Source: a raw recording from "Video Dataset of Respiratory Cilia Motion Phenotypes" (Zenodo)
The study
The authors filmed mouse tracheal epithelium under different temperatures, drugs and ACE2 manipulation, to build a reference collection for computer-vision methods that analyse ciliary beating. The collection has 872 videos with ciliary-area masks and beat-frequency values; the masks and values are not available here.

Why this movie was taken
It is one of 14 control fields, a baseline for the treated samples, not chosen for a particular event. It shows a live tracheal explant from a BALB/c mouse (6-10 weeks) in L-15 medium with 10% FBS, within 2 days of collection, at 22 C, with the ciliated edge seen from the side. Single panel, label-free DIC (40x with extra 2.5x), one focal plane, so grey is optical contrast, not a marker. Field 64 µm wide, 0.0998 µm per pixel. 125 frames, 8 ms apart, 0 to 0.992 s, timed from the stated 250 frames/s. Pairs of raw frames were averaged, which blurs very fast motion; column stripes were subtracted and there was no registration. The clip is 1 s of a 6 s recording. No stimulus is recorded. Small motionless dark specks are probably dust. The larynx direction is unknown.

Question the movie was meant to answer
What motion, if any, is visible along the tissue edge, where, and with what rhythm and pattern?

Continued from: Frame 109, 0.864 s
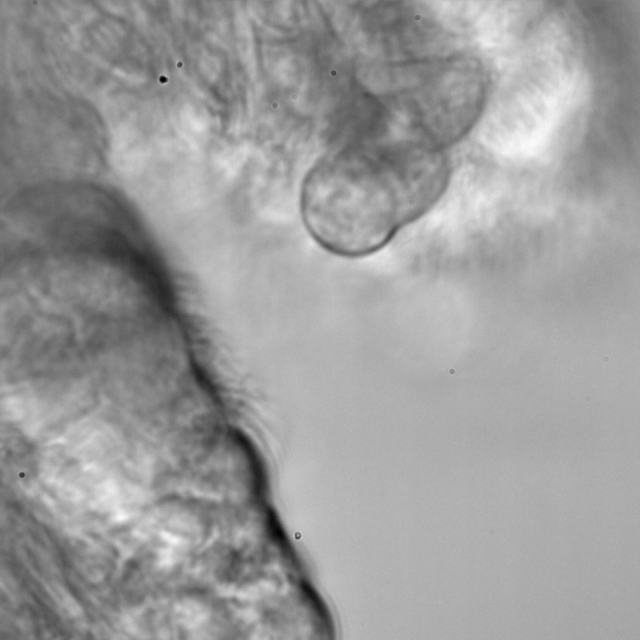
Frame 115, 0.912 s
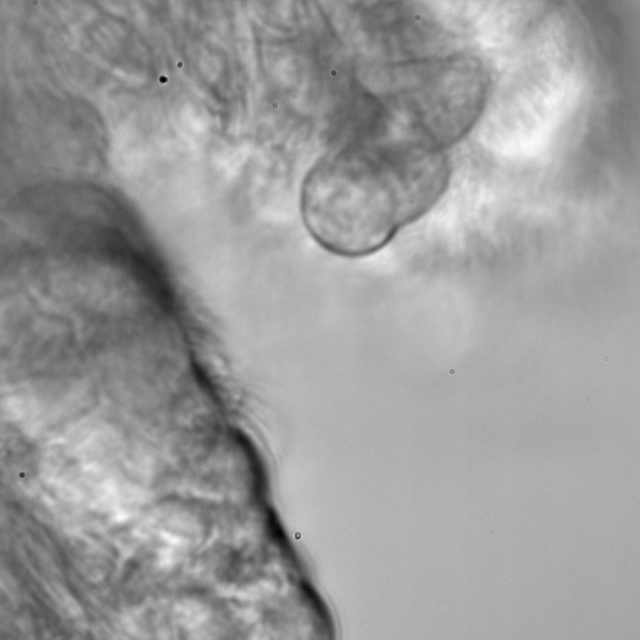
The multiciliated cells gather the main group at the end of recovery and start the next sweep. Clusters remain short and dense, hooked toward the bulge, through about 0.872-0.896 s. At 0.904-0.912 s shafts begin to extend low toward the bulge, close to the 0.91 s that a 124 ms period predicts. The neighbours that moved in opposite directions near 0.848 s now go the same way, so the group is coming back into step.

The clustered posture lasts several samples, whereas the sweep itself has been much quicker. That fits a beat in which cilia recover bent and close to the surface, wait briefly, then strike, although individual shafts overlap too much here to time each part.

The apical surface beneath stays still.

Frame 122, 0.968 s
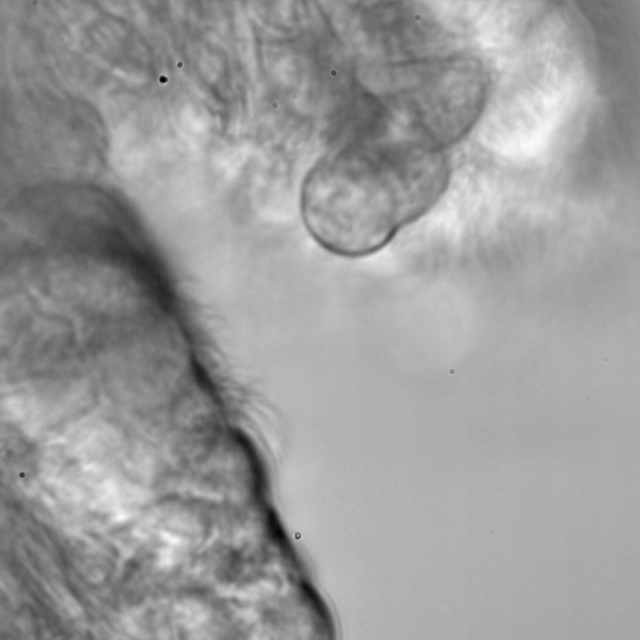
The multiciliated cells complete this sweep and return from it, so the beat holds to nearly the end of the clip. Main-group cilia bundle into a long, tapered cluster reaching low toward the bulge at 0.920-0.928 s. By 0.936-0.944 s it has drawn back into a dense, arched clump, and the shafts retreat and spread as separate curved cilia by 0.960-0.968 s. The sweep, near 0.920 s, comes 136 ms after the one at 0.784 s. Seven intervals since 0.080 s, counting the weak fifth and sixth beats, average about 120 ms, or 8 Hz.

The arched clump at 0.936 s closely repeats the posture at 0.112 s, so the group can still assume its early shape after the looser beats. So complete a recovery of posture makes lasting damage or loss of focus unlikely as the cause.

Streaks sharpen again in the opposite fringe, as a second beating patch would produce. The beat shows no detectable run-down, while coordination between neighbours is good at times and poor at others.

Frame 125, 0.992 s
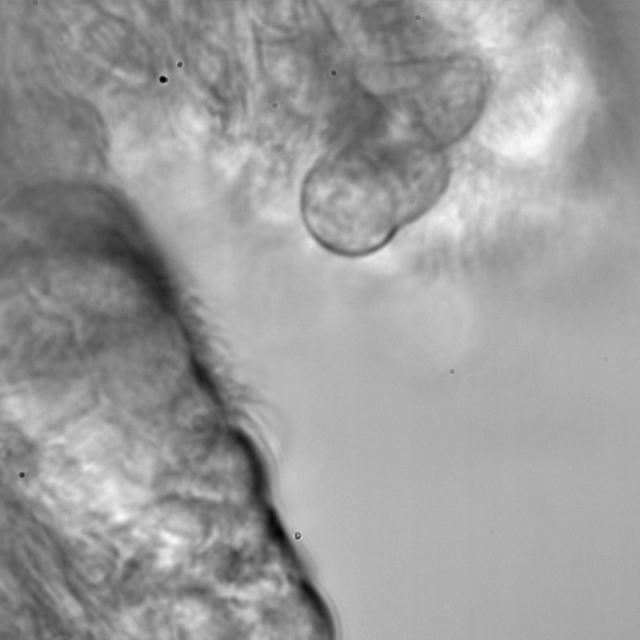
The multiciliated cells reach the end of the clip between strokes, with no detectable change of pace. Main-group cilia are short and crowded at 0.976-0.992 s, a few shafts projecting, much as they stood early in the clip before the sweep near 0.080 s. The next sweep would be expected around 1.04 s, after the clip.

Over this second, axonemal dynein drives a patch about 20 µm long in which the rate differs from place to place. The main group, 8-14 µm from the bulge, makes about eight beats, one every 124 ms. Cilia beside the bulge sweep over it in about 0.1 s and return more slowly, with no shared rhythm, while the cell surfaces beneath stay still. Within the main group, cilia nearer the bulge tend to lead by one or two samples, but the lag loosens after about 0.65 s.

The faster, higher stroke toward the bulge is probably effective. A travelling wave remains provisional, and the movie does not show whether the beating moves fluid or mucus.

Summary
Multiciliated cells of the mouse trachea bend their cilia by ATP-powered dynein sliding of axonemal microtubules. In the intact airway, a fast effective stroke and slower, bent recovery move fluid and mucus toward the larynx. Here one patch about 20 µm long beat throughout the second at 22 C, while the cell surfaces beneath stayed still. Its main group of cilia, 8-14 µm from a bulging neighbour, swept toward the bulge and returned about eight times, roughly every 124 ms, or 8 Hz. The outward sweep was about twice as fast as the return and ran higher above the surface, so it is probably the effective stroke. Cilia beside the bulge moved more slowly, crossing it in about 0.1 s, without a shared rhythm. Synchrony within the main group loosened after about 0.65 s and was largely regained by 0.936 s. On the opposite tissue, an out-of-focus fringe moved continuously and a patch beyond it reversed about every 0.46 s, probably slowly beating cilia. Net transport was not visible.

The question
The movie answers this partly. Where and whether cilia move is clear: they beat in one stretch of the near epithelial edge, up to and just over the bulge, and probably in two out-of-focus areas opposite. The rhythm of the main group is fairly clear, about 8 Hz. Its sweeps fall near 0.080, 0.200, 0.320 and 0.448 s, less clearly until about 0.66 s, then near 0.784 and 0.920 s, and the arched posture recurs near 0.112, 0.232, 0.360, 0.488 and 0.616 s. After 64 ms the cilia are at an unlike phase, so 16 Hz would count both passes of each beat. This is slower than the 12.6 Hz average reported for mouse trachea at 22-24 C (PMC4199259). Two similarly named control fields mostly repeat even more slowly, and another control field is faster, at roughly 10-14 Hz. One frequency does not describe the whole edge here. The stroke asymmetry and a small lag are visible, but effective-stroke direction is only probable and a travelling wave is not established.

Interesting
First, cilia within about 20 µm differ in rate: about 8 Hz in the main group, slower beside the bulge, and probably near 2 Hz in the opposite patch. Adjacent multiciliated cells may each set their own pace, with fluid coupling too weak to lock them. Confidence in the difference is moderate to high, in the cause low, since the bulge could load or tilt its cilia. Membrane labels to mark cell borders, with beat maps from the full 6 s recording, would test it.

Second, the main group lost its common posture after about 0.65 s and regained it by 0.936 s without an obvious change in pace. Each cilium may keep its own rhythm while weak coupling sets the phase. Confidence is moderate to low, since tilt through focus could mimic it. Phase tracking in media of different viscosity would test it.

Third, main-group cilia nearer the bulge led by 8-16 ms, suggesting a wave running away from the bulge, against the probable effective stroke. Confidence in the lag is moderate, in the wave low, because tip travel contributes. Waves measured in six other species mostly ran with transport (PMC8827335). Imaging at 500 frames/s or more, with tracer beads to show flow, would test both.

